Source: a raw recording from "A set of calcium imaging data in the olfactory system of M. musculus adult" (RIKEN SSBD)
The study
The authors use in vivo two-photon GCaMP imaging at several levels of the adult mouse olfactory system, from sensory neurons to mitral/tufted cells, to compare activity during nasal airflow and during odors at several dilutions.

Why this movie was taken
It is one odor trial of many, here hexanoic acid (1:100, inferred from the file name), in a living tracheotomized mouse. Mitral/tufted cells of the olfactory bulb carry the calcium sensor GCaMP3; the structures are inferred to be their dendrites in glomeruli. Artificial sniffing, one cycle per 0.6 s, is inferred. Both panels show the same 509 x 509 µm field. Left: fluorescence in gray. Right: dF/F against the mean of 48-53 s; black no change, red to yellow to white increase, blue to cyan decrease. Frames are 0.429 s apart (3-frame running mean), covering 39.9 to 77.3 s of an 81 s recording. Odor times are not recorded; onset near 55 s is inferred from signal timing in the series. Single sniffs cannot be resolved, fast flicker or banding may be aliasing, and motion and bleaching are not corrected.

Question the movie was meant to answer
Does mitral/tufted cell fluorescence change around the odor period, and if so where, when and in which direction?

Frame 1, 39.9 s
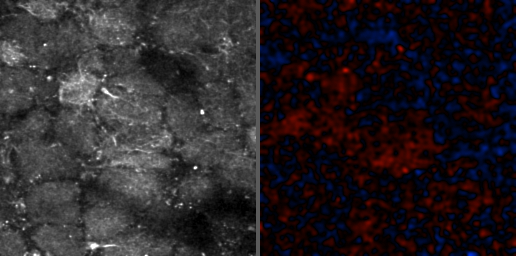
Mitral and tufted cells, the output neurons of the olfactory bulb, send apical dendrites into glomeruli, the rounded, tufted compartments packed side by side here, with darker gaps between them that probably hold blood vessels and periglomerular cell bodies. Each glomerulus is known to collect axons from sensory neurons expressing one odorant receptor. Their glutamate excites the tuft, while periglomerular and short-axon cells inhibit it, so a tuft's calcium can rise or fall. GCaMP3 reports that calcium, slowly and only indirectly as firing. Because the mouse is tracheotomized, artificial sniffing sets nasal airflow apart from breathing, and airflow alone can drive some sensory neurons mechanically. Hexanoic acid will test which glomeruli the odor adds to or subtracts from this ongoing activity.

Now, about 15 s before the inferred onset, the tufts are near their resting level: most of the field shows only fine, mixed-sign noise. A group of central glomeruli sits slightly above its later 48-53 s reference, and this weak elevation ends rather sharply against neighbours that are flat or slightly below it. Such glomerulus-scale patterning suggests spontaneous or airflow-driven activity that differs between glomeruli, although sniff aliasing, slow drift or slight tissue movement could contribute. It is not evidence of an odor response.

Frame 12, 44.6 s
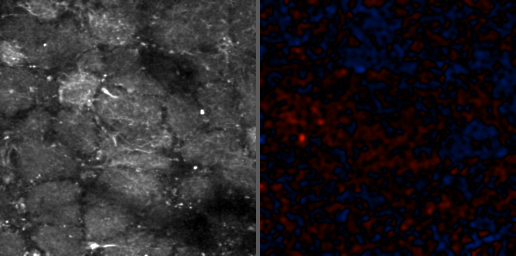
The mitral and tufted cells are still at baseline, with small fluctuations that differ between glomeruli and no odor-like change. The weak elevation of the central tufts fades toward the reference level, as modest ongoing activity would. The patch left of centre, about 10% high near 41 s, sinks slowly and stays raised for longest, which looks more like drift.

One glomerulus toward the right edge brightens weakly near 40.8 s, is nearly flat in between, and brightens again near 43.8 s. By 44.6 s that rise is gone, while a neighbouring glomerulus and a patch beside the dark vessel-like gap dip slightly. Spontaneous bursts or airflow-driven input to sister tufts could produce such brief rises, and local periglomerular inhibition or a lull in input could produce the dips. Sniff aliasing fits these rises poorly: a 0.6 s sniff sampled every 0.43 s would return about every 1.5 s, and nothing rises midway. The tissue just below the central glomerulus does waver at about that interval, so its cells probably follow the sniff. The tufts and bright processes keep their positions, so large tissue movement is unlikely. This is the background against which an odor response must stand out.

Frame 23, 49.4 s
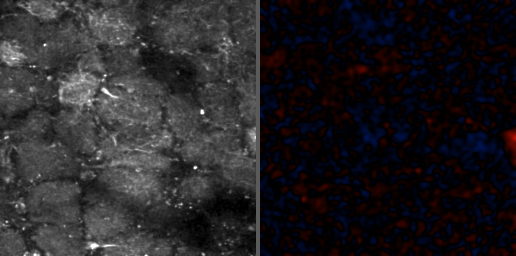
Mitral and tufted cells remain in pre-odor activity, with brief changes confined to particular glomeruli. The central tufts brighten together near 45.5 s, up to a sharp border with neighbours on the right, then fade over the next 2 s. This rebound weakens slow drift as an explanation for the central tufts and favours shared fluctuating input, perhaps airflow-driven, although sniff aliasing remains possible. The patch left of centre instead sinks steadily to reference, as drift would. A glomerulus above the central tufts dips around 46.3-46.8 s and mostly recovers.

By 49.4 s, a tuft cut off by the right edge shows the strongest rise so far, having been near reference at 48.5 s. Such a fast, local rise probably reflects a burst of sensory input or synchronized firing of sister cells. Bright processes elsewhere show no paired gain and loss along their edges, so tissue movement is a less likely cause. The glomerulus next to it is slightly low, but it already was at 48.5 s, so this rise did not start that dip. The rise precedes the inferred odor onset. The flatter field is partly expected, since these last frames fall within the reference window.

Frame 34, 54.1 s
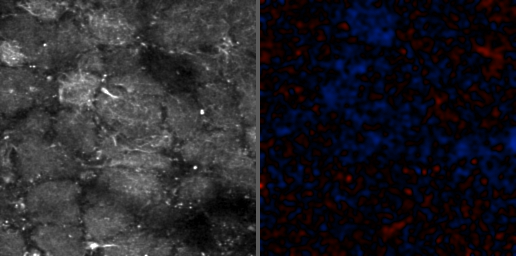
Mitral and tufted cells still show glomerulus-specific fluctuations, now mostly downward. Central tufts rise weakly together near 50.2 s, then fade and fall slightly below reference by 52.4 s, another rebound that fits shared fluctuating input. Near 53.2 s the densely labelled glomerulus left of centre and its large central neighbour dip more clearly; by 54.1 s these dips have weakened, while a glomerulus above them is low. Lulls in sensory input or periglomerular inhibition could lower tuft calcium this way. Lower glomeruli show no matching fall, arguing against bleaching alone, but sniff aliasing remains possible.

The edge tuft's burst fades to reference by about 50.6 s, and the tuft drops about 12% below it from 52 s. It was nearly as low around 43.5 s, before any burst, so this may be its quiet state rather than inhibition; the burst also raised the reference a little. Weak gains persist in a patch toward the upper right. With odor onset only inferred, these changes are not yet an odor response; sustained change in the same glomeruli would be better evidence.

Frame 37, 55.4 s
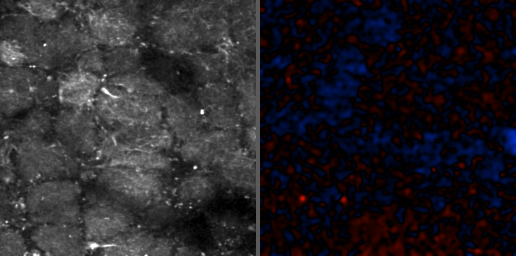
Mitral and tufted cells begin to diverge across the field near the inferred odor onset, but no strong odor response has appeared. The large central glomerulus returns to reference by 54.5 s, so its dip was transient. The densely labelled glomerulus left of centre and the small glomerulus just above it stay mostly low to 55.4 s, while the one near the top deepens to 54.9 s and then partly recovers. Reduced sensory drive or periglomerular inhibition could do this.

The edge tuft stays about 15% low. Its earlier burst raised the fixed reference by only a few percent, so most of this low level probably reflects a lull in its input. The patch toward the upper right loses most of its weak gain.

At 55.4 s, a faint, diffuse rise appears along the lower edge, across glomeruli and the dim tissue beside them. It may be early odor-evoked input, but its poor match to glomerular borders also fits out-of-focus neuropil signal, slight movement or aliasing. Persistence and sharpening to particular glomeruli would favour odor.

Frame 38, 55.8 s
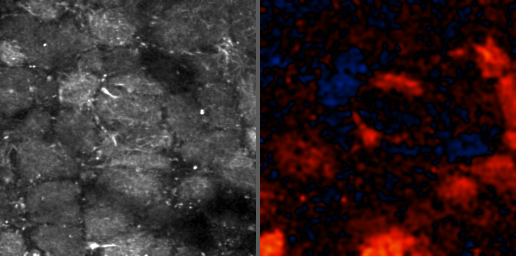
Mitral and tufted cells now switch from scattered fluctuations to a coordinated, glomerulus-specific rise, the first convincing candidate for an odor response. Within about one frame, tufts brighten in the lower-left corner, at the lower edge, along the right side and in the upper right. A band at the upper border of the large central glomerulus and a small patch at its lower left also rise, while a glomerulus on the lower left gains weakly. Hexanoic acid is probably activating several receptor types, whose sensory axons release glutamate onto these tufts. The faint lower-edge rise has sharpened into a glomerulus-sized domain, favouring odor input over out-of-focus signal; frame averaging may have spread its onset earlier.

The edge tuft reverses from low to high, so its earlier fall was not lasting. The densely labelled glomerulus and its small upper neighbour stay low, as does one between the active right-hand tufts. Lateral inhibition could hold them down, but all were already low. Bright processes stay in place, arguing against movement; persistence must still exclude a brief airflow-driven burst.

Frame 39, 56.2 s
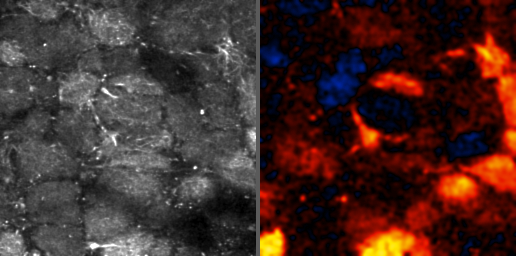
Mitral and tufted cells keep building the same response: the tufts that began rising at 55.8 s are all stronger, with the lower-edge, lower-left corner and rounded lower-right tufts gaining most. An unchanged map growing over successive frames favours hexanoic acid-driven receptor input over a brief burst, although frame averaging smooths the true rise and a longer airflow change is not excluded.

Calcium also rises along thin processes beside the lower-right tufts and in the upper right. The small patch at the lower left of the central glomerulus now looks like a branched process with radiating arms, matching a bright one in fluorescence, so it is probably a dendrite rather than a whole glomerulus. Back-propagating spikes could load such dendrites.

The densely labelled glomerulus and its upper neighbour stay low, and the one between the right-hand tufts does not deepen. The central glomerulus's interior and patches in the upper left now dip more coherently, perhaps through lateral inhibition, though similar dips occurred before odor. The active upper band ends sharply at that interior, so it may be a separate glomerulus.

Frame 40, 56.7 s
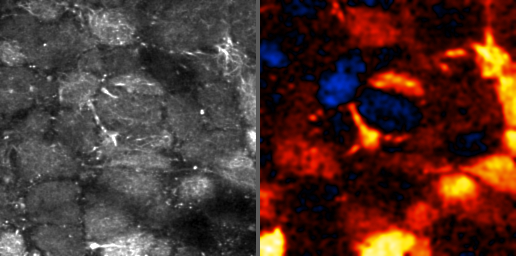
Mitral and tufted cells now diverge further: excited tufts keep gaining calcium while several glomeruli fall. The right-hand, lower-edge and lower-left corner tufts, the upper band and the thin processes all brighten in place, and the glomeruli near the top, on the lower left and just above the lower-edge tuft gain more weakly, by about 20%. Sustained growth strengthens the case for hexanoic acid-driven input, with weaker gains perhaps from less sensitive receptors. GCaMP3's slow kinetics also prolong the climb.

The densely labelled glomerulus falls most, to about 15% below reference, and one at the left edge follows. The central dip is shallower, about 4%, but now fills nearly the whole interior and stops at the glomerular outline, so the whole tuft probably shares a loss of drive. Lateral inhibition could cause this, but in other mouse bulbs such calcium decreases nearly always came with reduced glutamate input (PMC8059884), so weaker airflow-driven input is at least as likely. The low glomerulus between the right-hand tufts instead moves back toward reference, so suppression is not uniform beside active neighbours.

The branched structure's broad centre and arms suggest it may include a tufted cell body, not only the dendrite I proposed.

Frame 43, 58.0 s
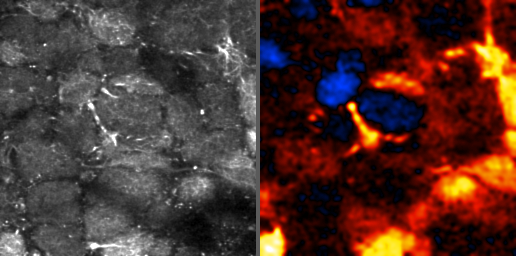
Mitral and tufted cells settle into a sustained response in most strongly driven glomeruli, while weaker responses divide. The right-hand and lower-left corner tufts and the upper band hold near their 56.7 s levels, but the lower-edge tuft has already lost about a fifth. The glomeruli near the top and on the lower left fade after 57.1 s, whereas the one just above the lower-edge tuft keeps a gain near 17%. Persistence over about 2 s, more than three inferred sniff cycles, further favours hexanoic acid over a brief airflow burst. The faders may receive weaker, adapting input or growing inhibition.

The densely labelled glomerulus falls further, to about 21% below reference, the left-edge one follows, and the central one stays low, consistent with lost ongoing drive or sustained lateral inhibition. The glomerulus between the right-hand tufts loses its dip by 57.1 s, so that earlier low was not lasting suppression.

In the branched cell, calcium keeps climbing along the long process, most at its rounded far end, after the broad centre has levelled off. Repeated back-propagating spikes may load it, though a separate cell body touching the process would also lag. It ends beside the suppressed glomerulus yet rises, so it probably does not share that tuft's input.

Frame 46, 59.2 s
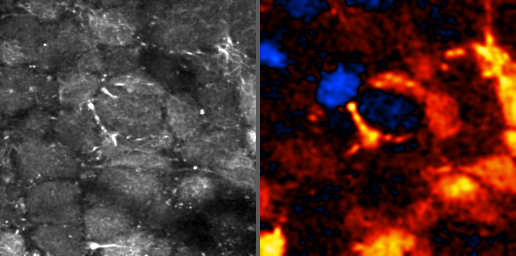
A new glomerulus joins the response about 2 s after the first ones: the tuft just right of the suppressed central glomerulus rises above its surroundings from about 58 s, then climbs to nearly 30% and fills a sharp glomerular outline by 59.2 s. It brightens in raw fluorescence too. Because the whole tuft ramps up together rather than in a wave from the active upper band, its sister cells probably share a slowly building drive. Slow, facilitating glutamate input occurs in other mouse glomeruli, hexanoic acid included (PMC8059884); less sensitive receptors or release from inhibition could also delay it, but so could a spontaneous burst like the edge tuft's before odor. Whether it lasts will help decide.

Most strongly driven tufts are already declining. The lower-edge one has lost over a third of its peak, and the lower-left corner and upper-right ones over a fifth, perhaps through adaptation or inhibition. The densely labelled glomerulus stays low, its small upper neighbour returns close to reference, and a glomerulus at the upper left, cut off by the top edge, starts to fall only now. Their suppression therefore does not share one time course, arguing against a single uniform inhibitory signal or bleaching.

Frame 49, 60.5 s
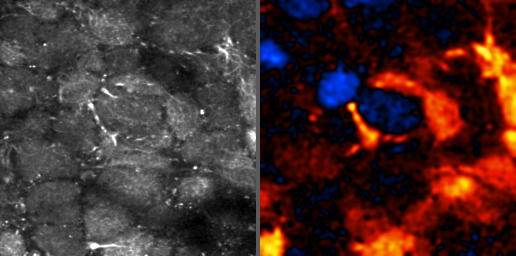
The late-recruited glomerulus slows its rise toward a plateau. The tuft just right of the suppressed central glomerulus gains a little more calcium by 59.7-60.1 s and holds it to 60.5 s, nearly 2 s after its strong rise. The edge tuft's pre-odor burst was gone in a little over 1 s, so this persistence weakens the spontaneous-burst explanation and favours delayed odor-driven input or release from inhibition, although GCaMP3's slow decay lengthens any signal.

The early responders keep their map but go on losing strength: the lower-left corner, lower-edge, broad and rounded lower-right tufts all weaken, as does the long process of the branched cell, and the glomerulus near the top has lost its brief gain. Receptor adaptation or growing feedback inhibition could cause this while the late tuft still climbs; bleaching alone would not raise that tuft.

The densely labelled and left-edge glomeruli stay more than 20% low and the central one about 6% low, while the glomerulus cut off by the top edge has now sunk about 10% below reference. Suppression is therefore still gaining ground during odor. Lost airflow drive or sustained lateral inhibition both remain possible.

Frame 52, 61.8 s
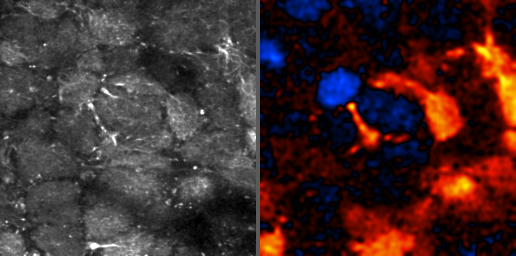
Mitral and tufted cells now drift apart further: early-driven tufts lose some calcium while the late-recruited glomerulus still gains. By 61.4 s the tuft just right of the suppressed central glomerulus is stronger, near 45%, and holds to 61.8 s, now about 3 s after its strong rise, so a brief spontaneous burst is even less likely. The edge tuft, the lower-left corner tuft and the broad lower-right one weaken, perhaps through receptor adaptation or feedback inhibition. Opposite trends in neighbouring tufts argue against bleaching or a uniform fall in airflow.

The glomerulus cut off by the top edge stays about 10% low. Its slow onset, seconds after the densely labelled one's, suggests a gradual loss of drive or growing inhibition. Tissue just below the central glomerulus dips only 3-4% at 61.4-61.8 s. This tissue has wavered about every 1.5 s since before odor, as a 0.6 s sniff would appear at this frame rate, so the dip probably belongs to a sniff-driven rhythm rather than to spreading inhibition. A patch between the branched cell and the densely labelled glomerulus is also slightly low, too little to call suppression. The established suppressed glomeruli stay low.

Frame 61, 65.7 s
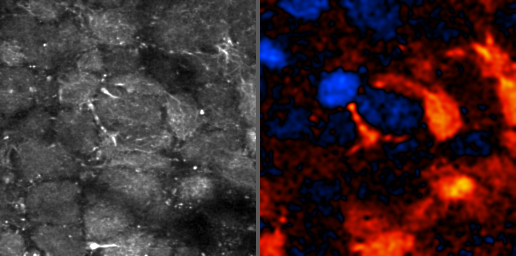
Mitral and tufted cells are in a slowly declining plateau: the same glomeruli stay excited, about 10 s after the response began, but several lose calcium. The tufts along the right edge, in the upper right and in the lower-left corner weaken most by 65.7 s, as does the branched cell's long process, while the rounded lower-right tuft stays strong. The small edge tuft interrupts its decline with a brief rise near 64 s. The late-recruited glomerulus barely declines, now almost 7 s after its strong rise, which nearly rules out a brief spontaneous burst. Unequal decline suggests receptor adaptation, the main source of such habituation in other mouse work (PMC4585128), or feedback inhibition.

Two weaker glomeruli have changed sign. The one near the top, briefly excited at first, is now 5-9% below reference, while the small one above the densely labelled glomerulus has climbed from its early dip to a gain of similar size, so input and inhibition probably keep shifting during odor.

Weak suppression appears between the late-recruited glomerulus and the lower-right tufts, as scattered patches at 64.0 s that join by 65.7 s. Tissue just below the central glomerulus still wavers about every 1.5 s, and the rounded lower-right tuft now does too, as sniff-locked input would. The two established suppressed glomeruli show no recovery.

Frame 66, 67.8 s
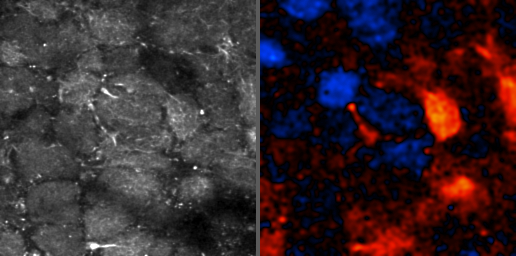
Mitral and tufted cells hold their plateau until about 67.0 s, then much of the excited map loses calcium together by 67.8 s. The rounded lower-right and lower-edge tufts, the glomerulus just above the latter, the upper band and the branched cell all fade, faster than their earlier slow decline. The lower-left corner tuft does not join this drop and continues its own gradual decay. A shared drop after about 12 s suggests that odor input is ending, although its offset is not recorded; a weaker airflow or a single low fluctuation could look the same until the fall persists.

The late-recruited glomerulus stays strong while the band beside it fades, supporting separate glomeruli. Its cells may have slower input, or less inhibition as neighbours quiet down.

Tissue just below the central glomerulus now falls across a broad patch to about 9% below reference, beyond its usual sniff-paced swing, perhaps through inhibition or lost excitation. The weak suppression between the late-recruited and lower-right tufts instead shrinks. The central glomerulus remains low; the densely labelled one is only slightly less low than before, so release from suppression may be just starting.

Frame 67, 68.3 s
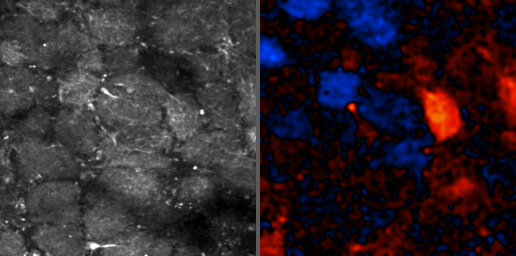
Mitral and tufted cells are losing the early-driven part of the response: the fall seen at 67.8 s continues, so a single low fluctuation is now less likely. The rounded lower-right tuft drops steeply, the lower-edge tuft comes close to reference, the broad lower-right tuft and the glomerulus just above the lower-edge one reach it, and the edge and upper-right tufts weaken too. Hexanoic acid input is probably ending, with GCaMP3's decay and frame averaging slowing the apparent fall; weaker airflow could look similar.

The late-recruited glomerulus dims only slightly and now stands out, so its cells probably have slower input or less inhibition. In the branched cell, calcium drains from the broad centre and adjoining process, but the rounded far end stops falling and edges upward. Slow calcium clearance cannot raise a signal, so this end probably has its own input, or belongs to another cell.

The central glomerulus and the tissue below stay low. The densely labelled one, about 23% low during the plateau, has risen to about 15% low, so its recovery starts while the excitation falls; lifting inhibition or returning airflow drive could both do this. The small glomerulus above it keeps the weak gain it has had since mid-plateau, so that is not an odor-offset rebound.

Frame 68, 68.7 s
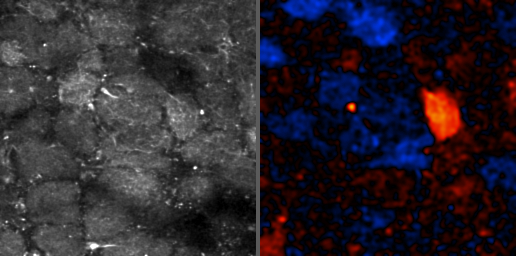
Mitral and tufted cells have now lost most of the early-driven excitation. The long tuft on the right edge shrinks to a few weak spots, the rounded lower-right tuft and the upper band fade close to reference, and the lower-left corner tuft keeps part of its signal. A third successive fall favours hexanoic acid input ending, although reduced airflow is not excluded.

The late-recruited glomerulus holds its level up to a sharp border, so the slight dimming at 68.3 s was not the start of its decay. Slow GCaMP3 decay alone would not spare one tuft, so its cells probably still receive input or excite one another.

The branched cell's long process slips just below reference while its rounded end brightens to nearly 50%. Opposite changes in touching structures favour a second cell, perhaps a small juxtaglomerular cell body about 12 µm across.

Suppression is splitting: the densely labelled glomerulus recovers most of the way, as inhibition lifts or airflow drive returns, while tissue below the central glomerulus falls further. The broad lower-right tuft, strongly excited during odor, sinks below reference, as does the glomerulus just above the lower-edge tuft, a possible undershoot if it lasts. The glomerulus near the top, excited only briefly at first, is now about 16% low.

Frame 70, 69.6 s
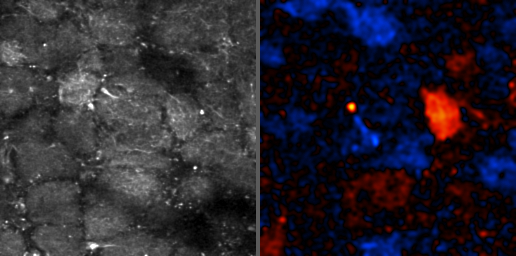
Mitral and tufted cells move from losing excitation to a mixed post-odor state, with some tufts undershooting and others recovering. The lower-edge tuft, excited during the odor, drops about 10% below reference by 69.6 s, and the broad lower-right tuft stays low, strengthening the undershoot idea. Lingering inhibition, spike-triggered afterhyperpolarization or adapted sensory neurons that respond less to airflow could do this.

The densely labelled glomerulus returns to reference by 69.1 s and stays there, ending its long suppression, while tissue below the central glomerulus becomes slightly shallower. Fading lateral inhibition or returning airflow drive could explain both. The glomerulus beneath that suppressed tissue gains weakly as a whole, and a small one above and to the right of the late-recruited glomerulus stays raised. The glomerulus just above the lower-edge tuft climbs back to reference after its brief dip.

The branched cell's process falls further below reference while its rounded end brightens to about 65%, twice its level at 67.8 s. A rise that begins as odor excitation ends suggests an offset response, perhaps release from inhibition, in another cell or a separately driven compartment; the tissue has not moved sideways, but a slight focus shift is not excluded. The late-recruited glomerulus dims only slightly, so its activity still outlasts the early response.

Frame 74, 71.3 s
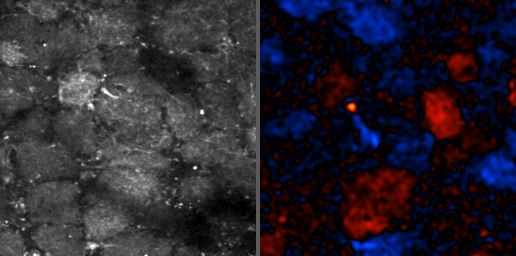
Mitral and tufted cells now lose the last strong odor-related excitation while others rise above their pre-odor level. The late-recruited glomerulus holds until 70.0 s, then declines to about half by 71.3 s, as does the thin process beside it. It began about 2 s after the early tufts and also fades seconds after them, which fits slower input or lingering recurrent excitation among sister cells. The rounded end beside the branched cell peaks near 67% at 70.0 s and turns down by 71.3 s, so its offset response lasts only a few seconds.

The gain beneath the suppressed tissue strengthens to about 10%. The glomerulus at its lower left brightens too, but it is not new: it was excited during odor, fell briefly to reference or below at 68.3-69.1 s, and now rises a second time, stopping at the still-low lower-edge tuft. The densely labelled glomerulus passes to a weak gain. Post-inhibitory rebound could produce this last gain; renewed airflow-driven input could raise all three. The first exceeds its pre-odor fluctuations many times over, whereas the densely labelled one's gain does not.

The broad lower-right tuft and the branched cell's process stay low, so their undershoot is lasting.

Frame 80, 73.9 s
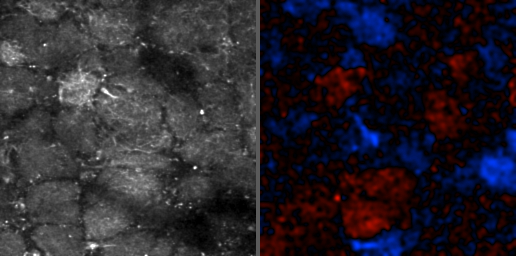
Mitral and tufted cells are losing the last odor-linked excitation. The late-recruited glomerulus pauses at about half its plateau until 72.1 s, then fades to a weak, patchy gain by 73.9 s, the whole tuft declining together as if its sister cells share a waning drive. The rounded end beside the branched cell collapses faster, from about a third above reference at 71.7 s to near reference by 72.6 s, and dims in raw fluorescence too, while the process next to it stays below reference throughout. Having risen and fallen on its own, it is probably a separate cell or compartment whose offset firing has stopped, although a slight focus shift is not excluded.

The densely labelled glomerulus holds a gain of about 8% within its outline, while its small upper neighbour, raised during late odor, falls below reference by 73.4-73.9 s. Post-inhibitory rebound or renewed airflow drive could raise the first, which may in turn inhibit the second. The two lower glomeruli and a small one toward the upper right stay raised, while the broad lower-right tuft and the glomerulus near the top stay low, so post-odor activity has not simply returned to its pre-odor pattern.

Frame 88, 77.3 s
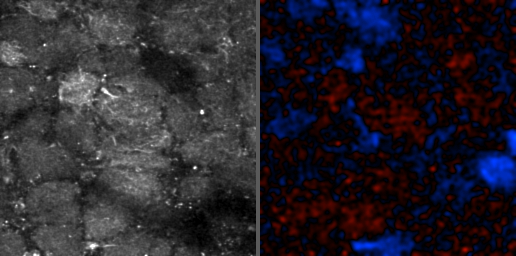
Mitral and tufted cells lose most of their remaining above-baseline calcium, while several tufts stay depressed. The late-recruited glomerulus is near reference by 75.2 s, ending the last odor-linked excitation. The upper of the two lower glomeruli weakens from 75.2 s, but the other holds until 76.0 s before fading, so each probably follows its own waning input. Both gains developed after odor excitation had dropped, the lower one as a second rise, and lasted several seconds, consistent with rebound or renewed airflow drive.

The densely labelled glomerulus fades a little, yet its small upper neighbour sinks further, to about 13% below reference, weakening my suggestion that the first was inhibiting the second. The central glomerulus's interior rises weakly at 77.3 s, perhaps on release from inhibition, but pre-odor fluctuations looked similar.

The broad lower-right, edge and lower-edge tufts, the glomerulus near the top and the branched cell's process remain low, the first two by about 20%, though the branched cell has begun to recover. Lingering inhibition, afterhyperpolarization or reduced airflow drive, perhaps from adapted sensory neurons, could sustain this; general bleaching cannot explain such local decreases, although a slight focus shift might affect the thin process.

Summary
Mitral and tufted cells extend dendritic tufts into glomeruli, where sensory axons excite them and local interneurons inhibit them; GCaMP3 reports the resulting calcium slowly and indirectly. From 39.9 to about 55 s, tufts fluctuated weakly, glomerulus by glomerulus, apart from one burst at the edge near 49 s. At 55.8 s, several glomeruli and a branched cell gained calcium together, most peaking by about 57.5 s and then declining unequally. The densely labelled glomerulus fell about 23%, the large central one only about 7%. The tuft beside the central glomerulus ramped up from about 58 s to a plateau near 45% by 61.4 s. Most early responders dropped together from 67.8 s, while the late tuft held until 70.0 s and reached reference by 75.2 s. The densely labelled glomerulus recovered by 69.1 s and then rose weakly; the lower-edge and broad lower-right tufts and the branched cell undershot. At 77.3 s, much of the field was near baseline, with several local depressions. Hexanoic acid input, shaped by adaptation and perhaps inhibition, probably explains the main sequence.

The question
The movie answers this largely. Fluorescence changes in both directions, glomerulus by glomerulus. Increases fill the right-hand, lower-edge, lower-left corner and upper-band tufts from 55.8 s, and the tuft beside the central glomerulus from about 58 s (60.5 s shows both). Decreases occupy the densely labelled, central and left-edge glomeruli, with slower ones at the top (60.5, 68.3 s). Most early excitation ends between 67.8 and 68.7 s; the late tuft outlasts it. Two other hexanoic acid trials of this field repeat the odor-period map almost exactly (correlations 0.96-0.98), starting within about a frame, while pre-odor fluctuations hardly repeat. A recurring stimulus is therefore very likely; hexanoic acid remains an inference, because odor timing is unrecorded and no airflow-only control was compared.

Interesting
1. The late-recruited glomerulus lags its neighbours by over 2 s and outlasts them by about 3 s, in all three trials. Slow, facilitating glutamate input, seen elsewhere with hexanoic acid (PMC8059884), could explain it, as could recurrent excitation or release from inhibition. I am confident of the timing, unsure of the cause. Glutamate or sensory-axon imaging would separate input from circuit effects.

2. The rounded end beside the branched cell falls during odor to about 32% at 67.8 s, then rises again to 67% by 70.0 s as the adjoining process undershoots. The other trials show this second rise too. It is probably a separate cell with an offset response; a focus shift is unlikely. Sparse labelling and z-stacks could decide.

3. Suppression and aftereffects differ by glomerulus. The lower-edge and broad lower-right tufts stay low to 77.3 s, and the top glomerulus turns from excitation to suppression. Lateral inhibition is one cause, but elsewhere such decreases usually mirror reduced glutamate input (PMC8059884). The changes are secure, their origin open. Sensory-axon imaging and local GABA receptor block would test both.

